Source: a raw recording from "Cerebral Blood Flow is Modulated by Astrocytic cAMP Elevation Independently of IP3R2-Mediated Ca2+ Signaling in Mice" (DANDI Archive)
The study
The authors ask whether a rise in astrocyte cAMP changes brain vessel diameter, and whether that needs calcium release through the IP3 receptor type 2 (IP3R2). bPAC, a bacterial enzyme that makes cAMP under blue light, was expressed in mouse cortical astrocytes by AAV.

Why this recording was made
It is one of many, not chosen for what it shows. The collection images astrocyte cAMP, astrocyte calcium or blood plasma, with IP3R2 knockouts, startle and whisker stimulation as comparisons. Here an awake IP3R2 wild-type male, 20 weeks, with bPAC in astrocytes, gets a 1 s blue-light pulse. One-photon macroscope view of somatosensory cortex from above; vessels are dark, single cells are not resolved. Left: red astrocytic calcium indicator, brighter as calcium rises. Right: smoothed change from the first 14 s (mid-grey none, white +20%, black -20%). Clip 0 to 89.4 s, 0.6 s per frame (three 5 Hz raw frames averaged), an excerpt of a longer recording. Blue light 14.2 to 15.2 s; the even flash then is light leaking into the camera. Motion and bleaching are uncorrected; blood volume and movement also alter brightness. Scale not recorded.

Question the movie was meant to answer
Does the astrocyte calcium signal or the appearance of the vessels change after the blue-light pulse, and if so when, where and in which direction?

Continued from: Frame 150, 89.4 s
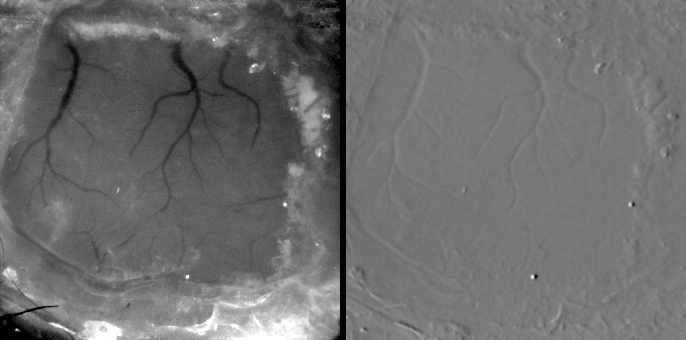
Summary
In this neurovascular unit, astrocytes contact penetrating vessels with their endfeet, and blue light should make bPAC raise their cAMP; IP3R2 can release stored calcium. Before the pulse, astrocytes showed no local signal, while pial vessel absorption fluctuated by about 10% and the mouse made small head shifts. During 14.2 to 15.2 s leaked light hid any response, and the head moved again by 15.0 s. From 15.6 s the astrocyte signal rose around the fine branches of the thickest trunk, reaching about 5% at 16.2 to 16.8 s while bone stayed near baseline. It fell to 1.5% by 19.2 s, then kept a weak regional excess that faded by roughly 40 to 50 s. The vessels darkened from 17.4 to 19.2 s and stayed slightly dark to about 26 s. Later they paled and refilled repeatedly, most strongly paling at 37.8 and 78 s, with tissue brightening together. No travelling calcium wave appeared, and no lasting vessel change remained by 89.4 s.

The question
The movie answers partly. The astrocyte indicator signal rises after the light, within 1.5 s of its onset, peaks about 2 s after onset in one region, and decays over tens of seconds. Another pulse in this mouse, two other wild types and one IP3R2 knockout brightened a similar region at the same time, so the link to the light is strong. The early part may include photoactivation of the indicator, which in R-GECO1 recovers within seconds (PMC3586699). The vessels darken, suggesting filling or slight dilation, 3 to 5 s after onset: absorption reaches about 9% above its pre-light average at 19.2 s and averages about 5% above until 26 s. The thickest trunk is then about 3% wider, near the limit of resolution and ending with a head shift. An equal filling came before the light, at 6.6 to 7.8 s, so a bPAC effect on vessels is unproven. Calcium dependence cannot be judged from one wild-type trial.

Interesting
1. The local astrocyte rise had a fast peak and a tail of over 20 s. In the single knockout viewed, the early peak was present but the regional tail was gone by about 27 s, when all the wild types still showed it. IP3R2 release might sustain the tail. The rise is nearly certain, its calcium origin moderate, the genotype difference low. Repeat across animals with bPAC-free and calcium-insensitive controls.

2. The vessels darkened after the pulse and stayed dark for about 8 s. This may be cAMP-driven dilation, spontaneous filling, or dilation by blue light itself, which occurs in naive mice (PMC5290324). Darkening is fairly certain, the cause low. Compare aligned diameters across light, no-light and bPAC-free trials with a plasma label.

3. The mouse's head shifted during the pulse and stayed displaced for about 10 s. The flash may have startled it; in other mice startle raises astrocyte calcium without a detectable cAMP rise (PMC6981284). The shift is certain, its cause low, because similar shifts came unprompted. Track face, pupil and locomotion, with masked light and bPAC-free mice.

